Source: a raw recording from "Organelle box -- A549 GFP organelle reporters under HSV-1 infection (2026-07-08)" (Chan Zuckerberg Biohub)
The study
Live A549 human lung adenocarcinoma cells, each well carrying one GFP-tagged organelle marker, are left uninfected or given mCherry-tagged herpes simplex virus 1 (HSV-1) at MOI 3 and imaged on a spinning-disk confocal. The collection pairs organelle reporters with label-free phase, a nuclear stain and the virus signal.

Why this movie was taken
It is one of 32 infected fields with this marker (wells B3, C3); 18 uninfected fields (A3, D3) are the controls. It was not chosen for what it shows. Top left: GFP-TOMM70, mitochondrial outer membrane, a maximum projection that may not span the cells' whole depth. Top right: phase reconstructed from brightfield, one plane. Bottom left: viral mCherry, which fills infected cells, one plane. Bottom right: Hoechst (DNA), one plane. Seven frames, at 0, 3, 6, 9, 12, 15 and 18 h after virus was added; 0.351 µm per pixel. Cells can move, divide or detach unseen between frames. Fluorescence is reduced in size, with gamma 0.7 and fixed contrast; the brightest parts can saturate. Bleaching, drift and focus are not corrected. Fields of one well may overlap and are not independent replicates.

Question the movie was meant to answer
What happens, if anything, to mitochondria, cell shape, nuclei and the viral signal over 18 h after HSV-1 is added?

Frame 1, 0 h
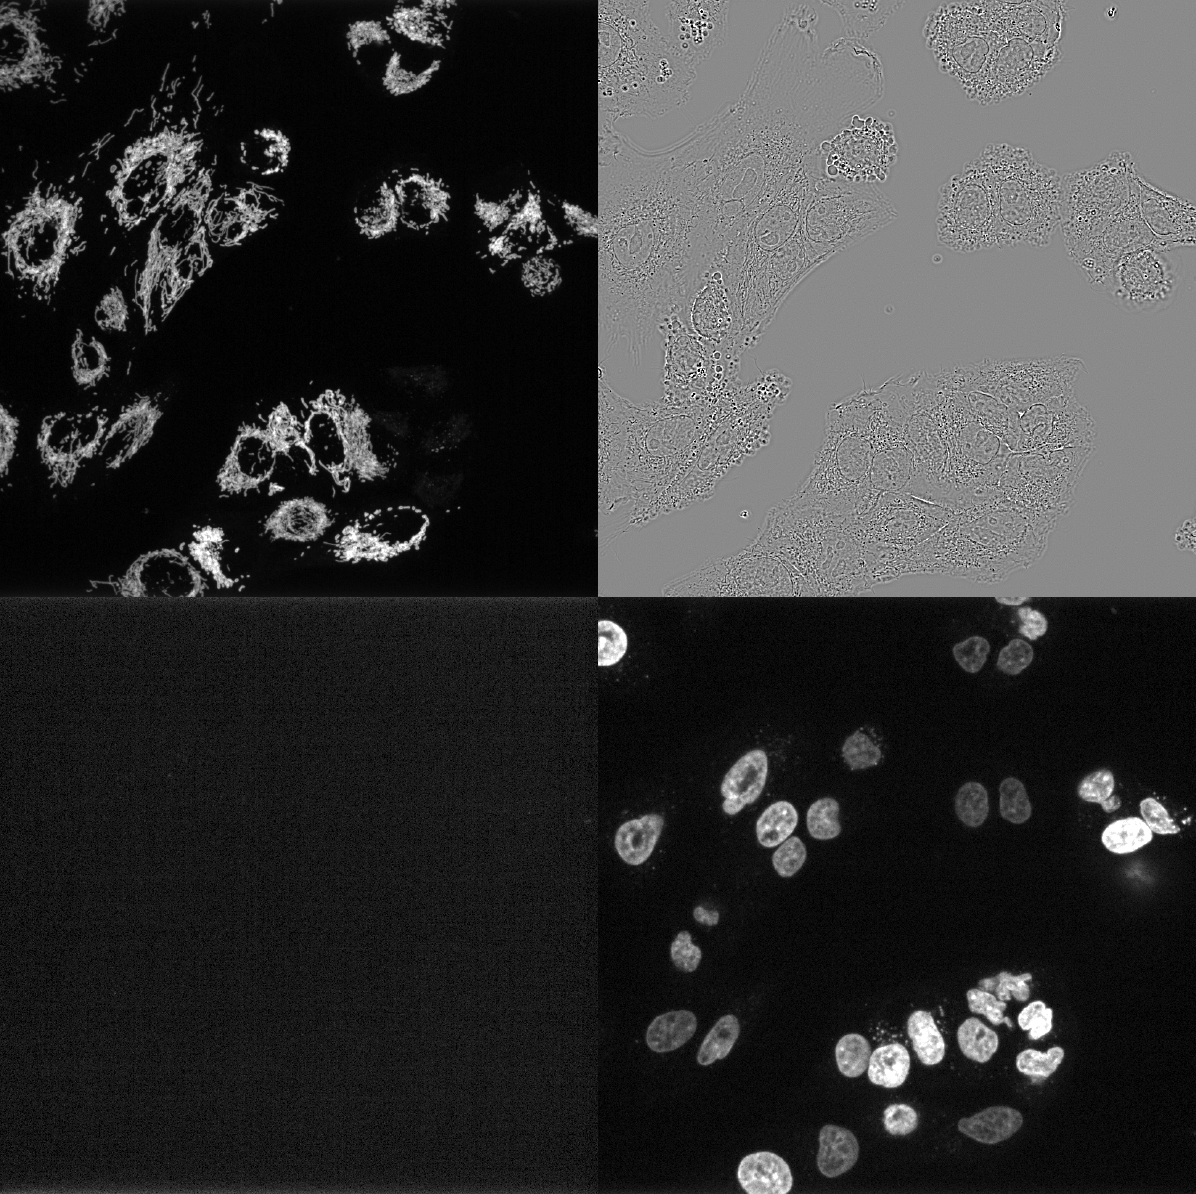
These A549 cells, an epithelial line from a human lung adenocarcinoma, carry GFP on TOMM70, an outer-membrane receptor that helps bring proteins made in the cytosol into mitochondria, so the tag outlines an organelle that cells continually fuse, divide and move along microtubules. HSV-1 is known to deliver its genome to the nucleus, express its genes in waves, replicate its DNA there and reorganise the host's cytoskeleton and chromatin. At MOI 3, about 95% of cells would receive virus if it were spread randomly, but they need not start together: in Vero cells at MOI 5 the onset of viral reporter expression still varied by more than 3 h [PMC5671993].

At 0 h no cell shows mCherry above background, as expected before viral genes have been expressed. Most cells are flat, in islands covering about 60% of the field, with threadlike mitochondria wrapped around the nucleus and, in the spread cells, reaching toward the edge. The population is already mixed: a blebbed, rounded cell holds punctate mitochondria, several others are compact and full of vesicles, and some nuclei in the lower island are lobed. Two central nuclei already lie within one vesicle-rich outline. This stress or irregularity is too early to blame on viral replication, so it is the baseline for later change. Several cells in the lower island barely express GFP-TOMM70; their dimness probably reflects uneven reporter expression rather than missing mitochondria.

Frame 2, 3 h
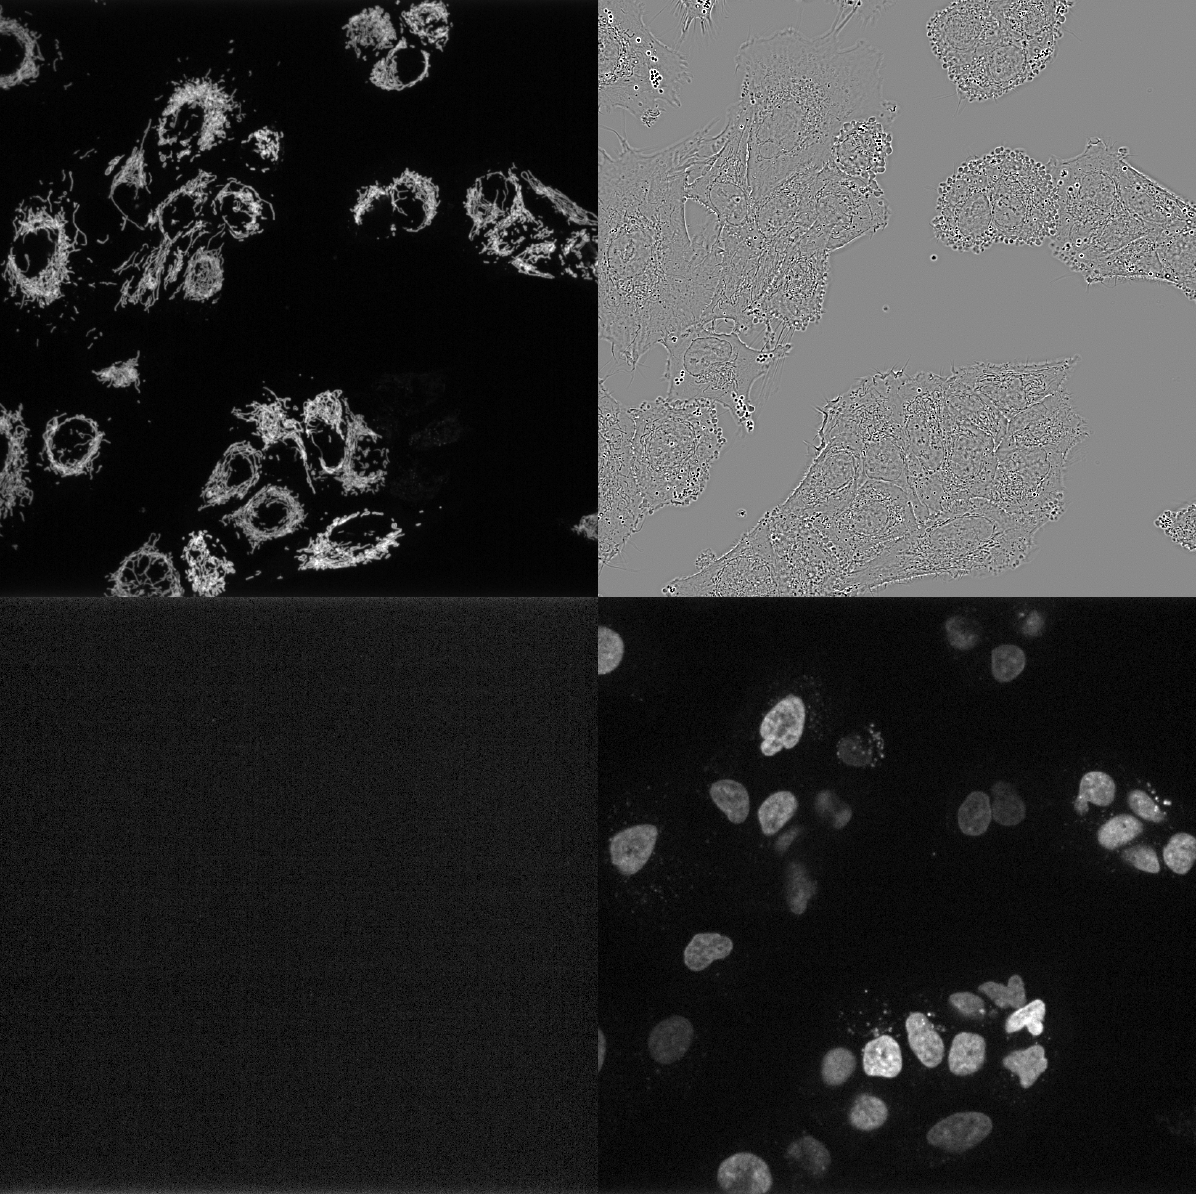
The cells are still behaving like a migrating, spreading epithelial culture, with no visible sign of infection. No cell shows mCherry above background. This does not mean virus has stayed out: in other work HSV-1 reaches the nucleus and begins immediate-early expression within a few hours, while a fluorescent reporter must also accumulate and mature.

Several compact cells have flattened. In the right-hand island the rounded cell is gone and flat neighbours fill its place, with mitochondria that were clumped now drawn into threads. A compact cell in the lower island has likewise spread its network around its nucleus. Some of the stress suggested at 0 h was therefore reversible, probably recovery from handling or ordinary rounding. The blebbed cell has not recovered, and the central pair has gained a more beaded, vesicle-rich margin.

Most mitochondria remain threadlike and perinuclear, so there is no general fragmentation. Hoechst is dimmer and some nuclei are blurred, probably from focus or bleaching, so I would not infer chromatin loss.

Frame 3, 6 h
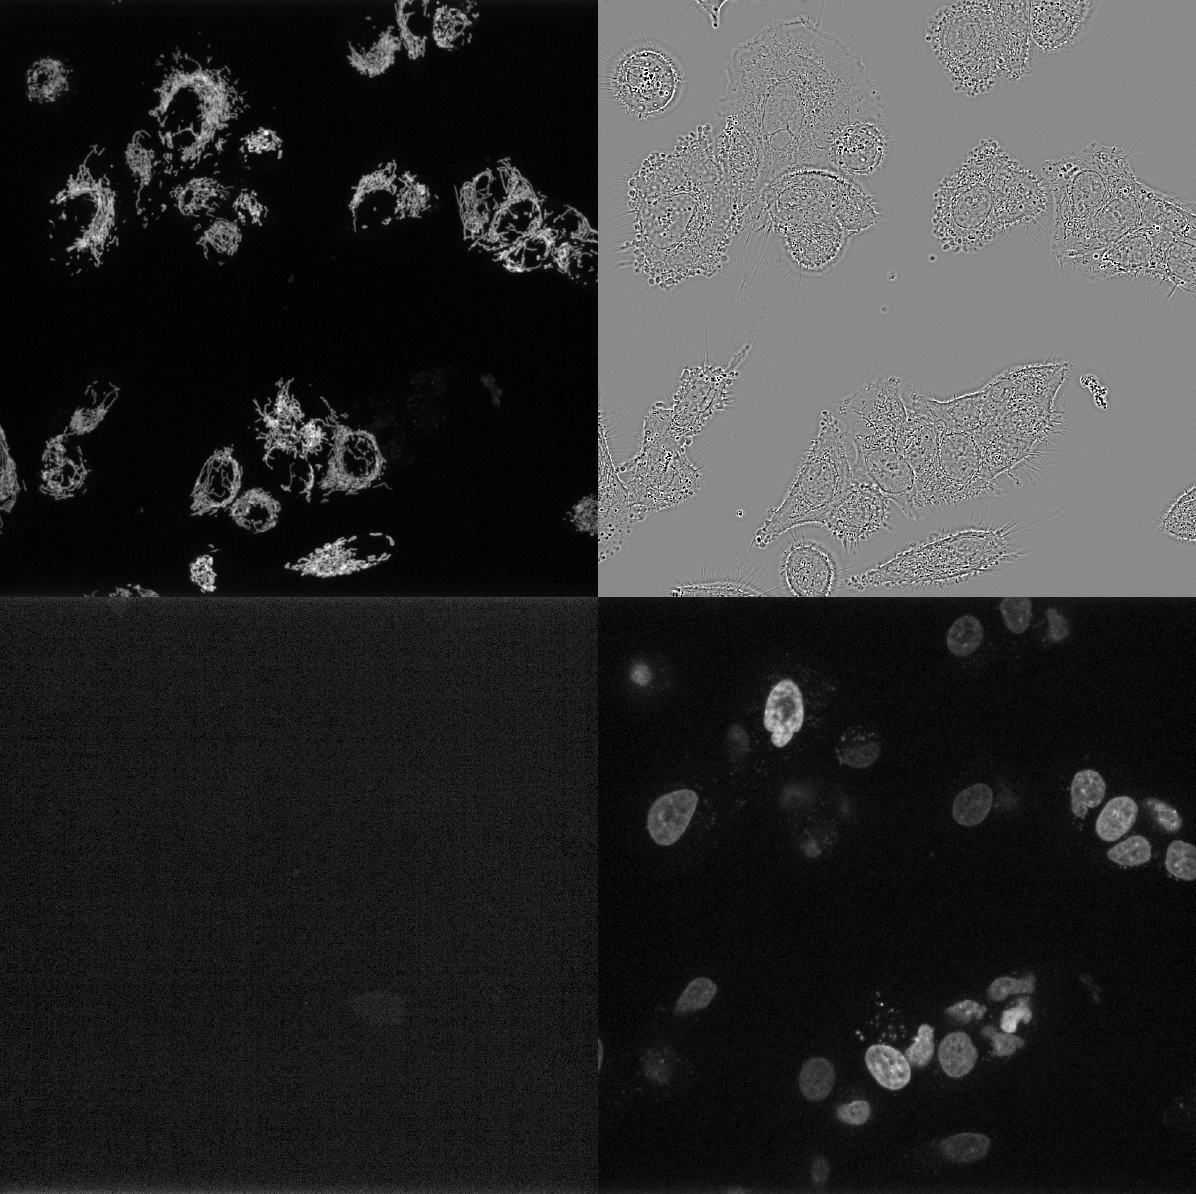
The cells are pulling in their edges and loosening from one another just as the first viral mCherry appears, fitting early HSV-1 cytopathic change. Across the upper-left and lower islands, broad lamellae have shrunk, gaps have opened and fine retraction fibres mark where edges were attached; two cells are now round. Cell cover has fallen from about 61% to 49% of the field since 3 h, while three uninfected fields spread further over the same hours, so imaging alone is unlikely to be the cause. mCherry is only just above background in one low-GFP cell of the lower island and, more doubtfully, at the upper edge. Retraction is thus far more widespread than detectable reporter. In other work HSV-1 remodels actin and adhesions early, so infection may precede visible mCherry.

The mitochondria follow the shrinking cytoplasm: outlying threads are mostly gone and networks crowd around or beside nuclei. Most remain threadlike; the elongated lower cell has short, thick elements, but it had them at 0 h. This suggests repositioning rather than fragmentation. Several dim, blurred nuclei lie in retracted cells, probably lifted from the focal plane. The large upper cell stays spread, so the response is uneven.

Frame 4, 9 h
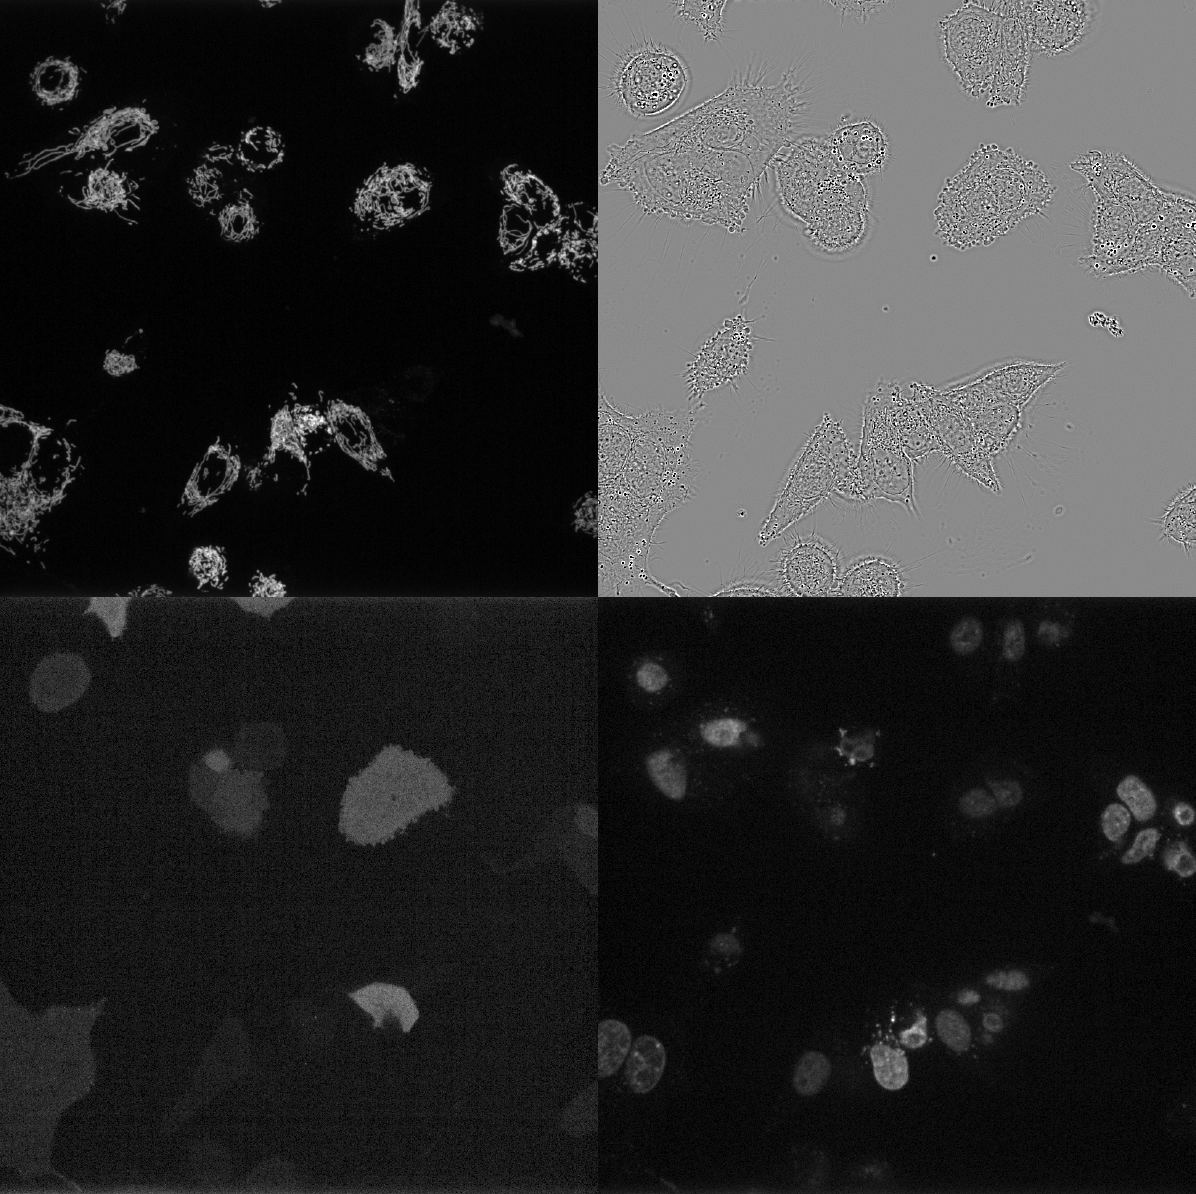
Infected cells are now producing viral mCherry in quantity, but not in step. Both faint 6 h candidates are clearly positive, as are the central pair, the upper-left round cell, its compact neighbours and the large cytoplasm at the left edge; about a third of the cell-covered area is above background. The range of levels probably reflects different viral doses and starting times. Retraction continues, with cell cover down from about 49% to 42%.

Shape does not track reporter level. The large upper cell has lost its lamella and drawn its mitochondria into long parallel threads without obvious mCherry, while the positive left-edge cytoplasm is broadly spread. Infection before detectable reporter could explain the former, since uninfected fields are still spreading at this time.

The central pair, enclosed in one outline since 0 h, now carries even mCherry, and its two formerly separate mitochondrial groups mingle around adjacent nuclei. Fusion is possible, since HSV-1 glycoproteins can fuse cells, but it could have been binucleate already.

Its mitochondria are a mixture of curved threads and short rods, and threads persist in many other cells, so fragmentation is not general. A few nuclei look hollow or ringed; chromatin pushed to the edge would fit HSV-1, but stress or focus could too.

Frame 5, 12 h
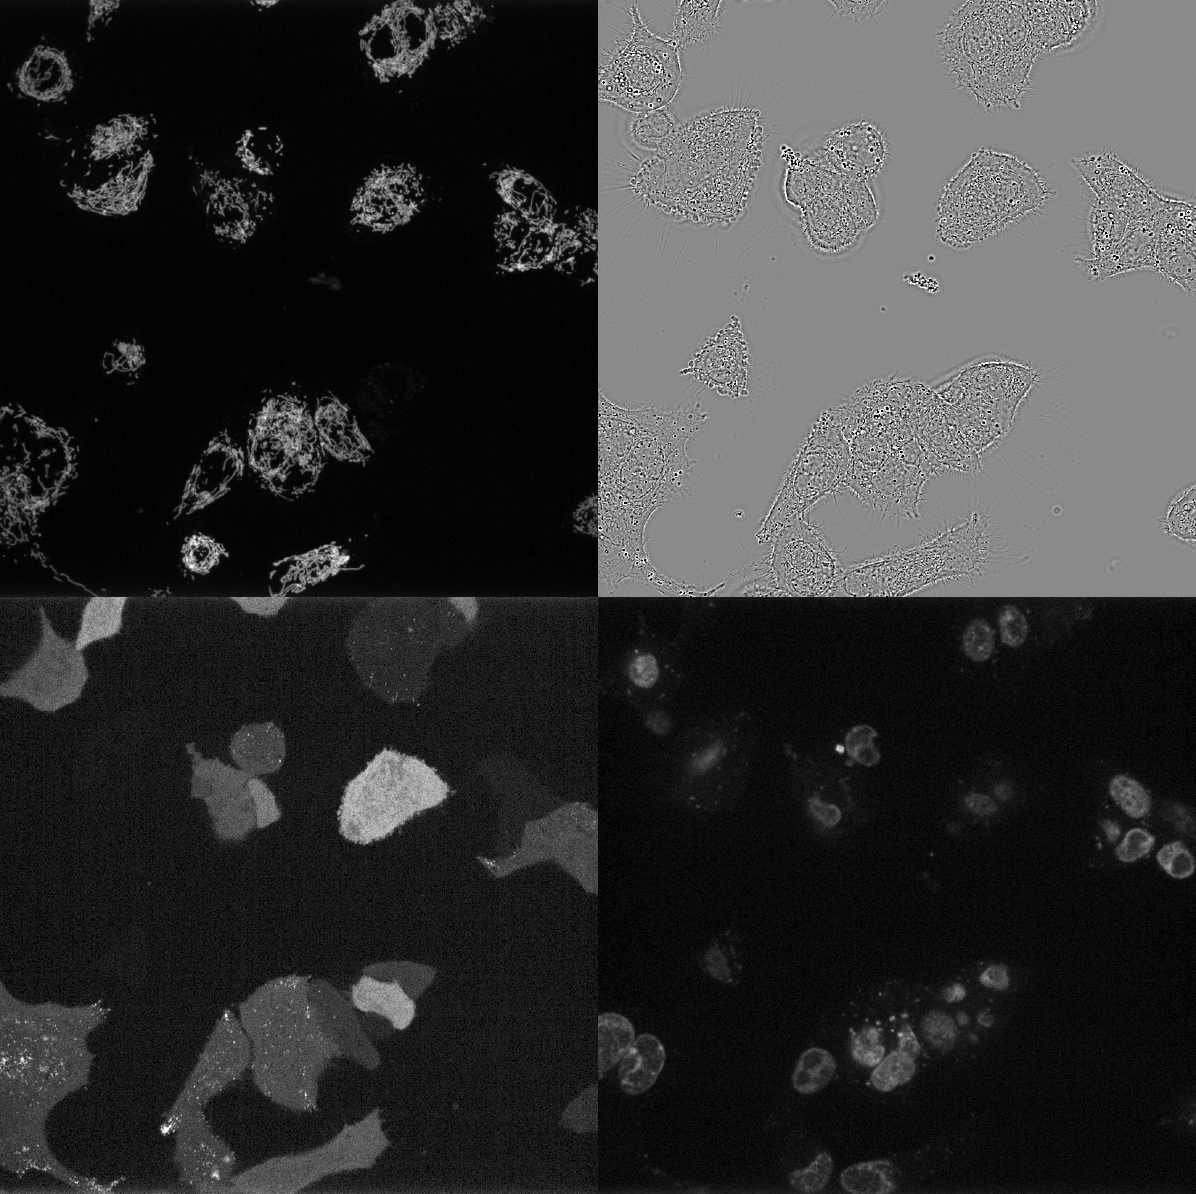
Viral gene expression is now detectable in most of the population: nearly every island contains mCherry-positive cells, cells dim at 9 h have brightened, and the positive share of the cell-covered area has doubled to about two thirds. The large upper-left cell and the small isolated cell remain without obvious signal. Sharp steps in mCherry between touching cells argue against general fusion, although two nuclei in the upper island now share one mitochondrial network.

Bright mCherry puncta have appeared in several moderately positive cells, often at margins and tips, but few are evident in the brightest central pair. They could be exported virus or endolysosomal reporter; I cannot tell which.

A few positive cells are spreading again: the round cell at upper left has extended processes, and a bottom cell has elongated. Others stay compact, so total cell cover is unchanged since 9 h at about 42%. Infection therefore leaves individual cells able to change shape, but the population has not recovered, whereas uninfected fields have kept filling in. Mitochondria re-expand in the cells that spread and stay largely threadlike there; in the central pair they look shorter than at 9 h.

More nuclei show bright rims and dark interiors, including in the positive right island, probably as viral replication compartments push chromatin outward.

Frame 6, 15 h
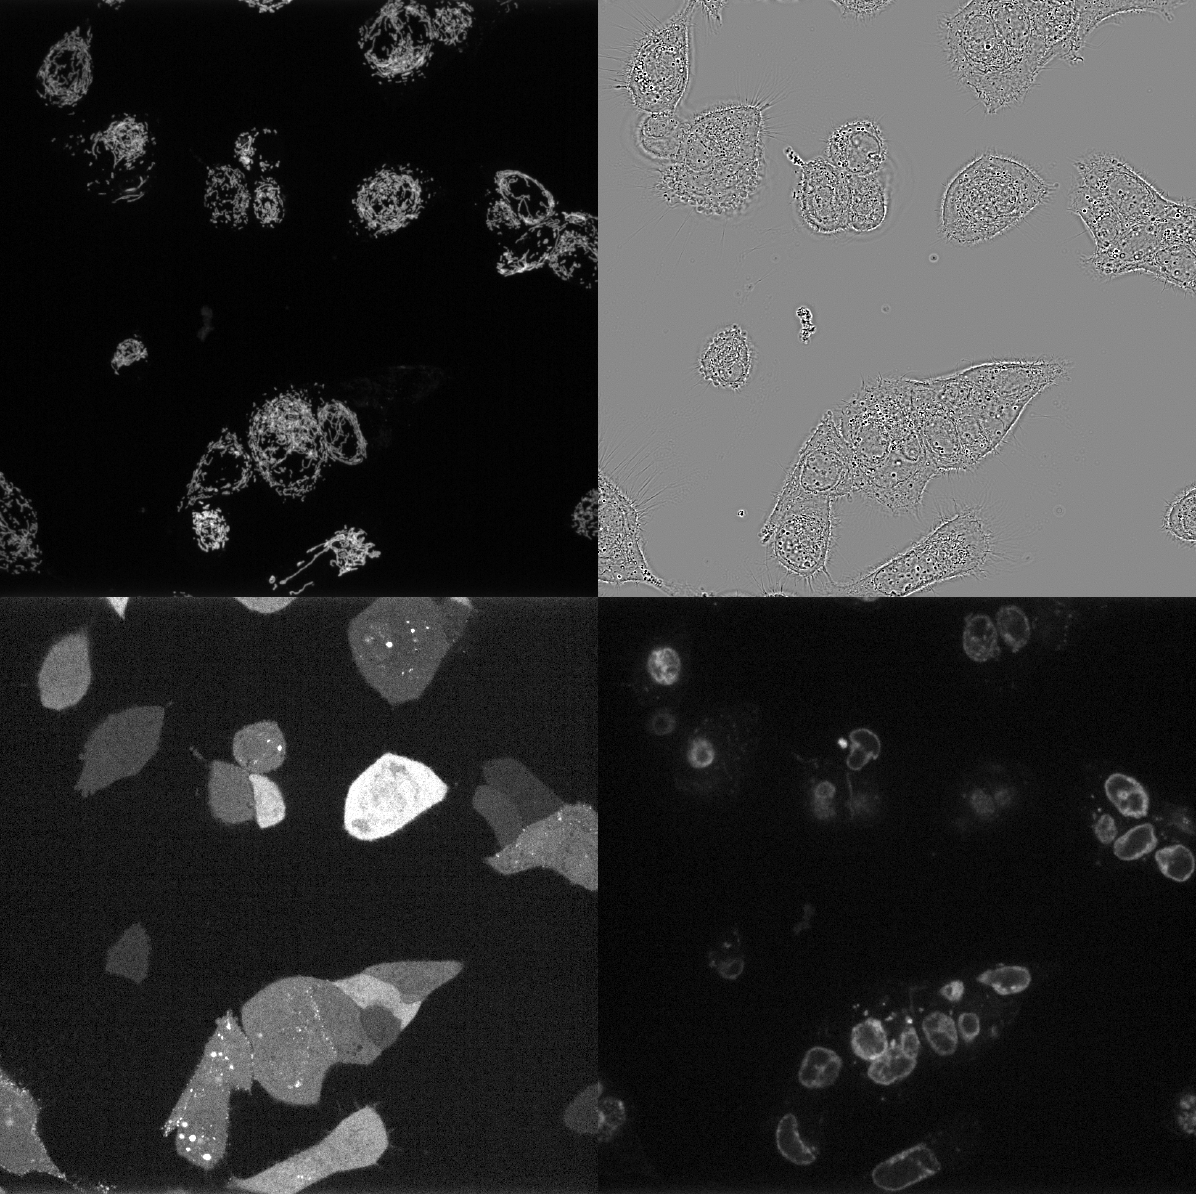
Infection now reaches almost every cell, and nuclei, mitochondria and attachments are reorganising around it. The large upper-left and small isolated cells carry dim, even mCherry; they were either slow after the first inoculum or infected by progeny virus, since HSV-1 can complete a cycle by this time. A small round cell beside the upper-left one still shows none.

The broad left-edge cytoplasm, spread until 12 h, has pulled back: its mCherry-filled area within the field drops by more than half, leaving fine fibres along its edge. Several other cells have compacted again.

Ringed nuclei are now common: in about half of those measurable the interior is dimmer than the rim, against under a fifth in uninfected fields. This strengthens the case for chromatin pushed outward by replication compartments; in other work that marginalisation grows gradually during infection [PMC6832731].

Mitochondria gather into threadlike bundles around nuclei in the right island, and in the elongated bottom cell they clump, leaving a few long threads. In the central pair and the tapered lower-left cell they are mostly short pieces, so shortening has begun in some cells.

In several cells mCherry puncta are fewer, larger and more internal, which favours endolysosomal accumulation over exported virus. A row along the border between two large lower cells could instead be junctional virus. Their mCherry levels have nearly equalised, but separate mitochondrial networks argue against fusion.

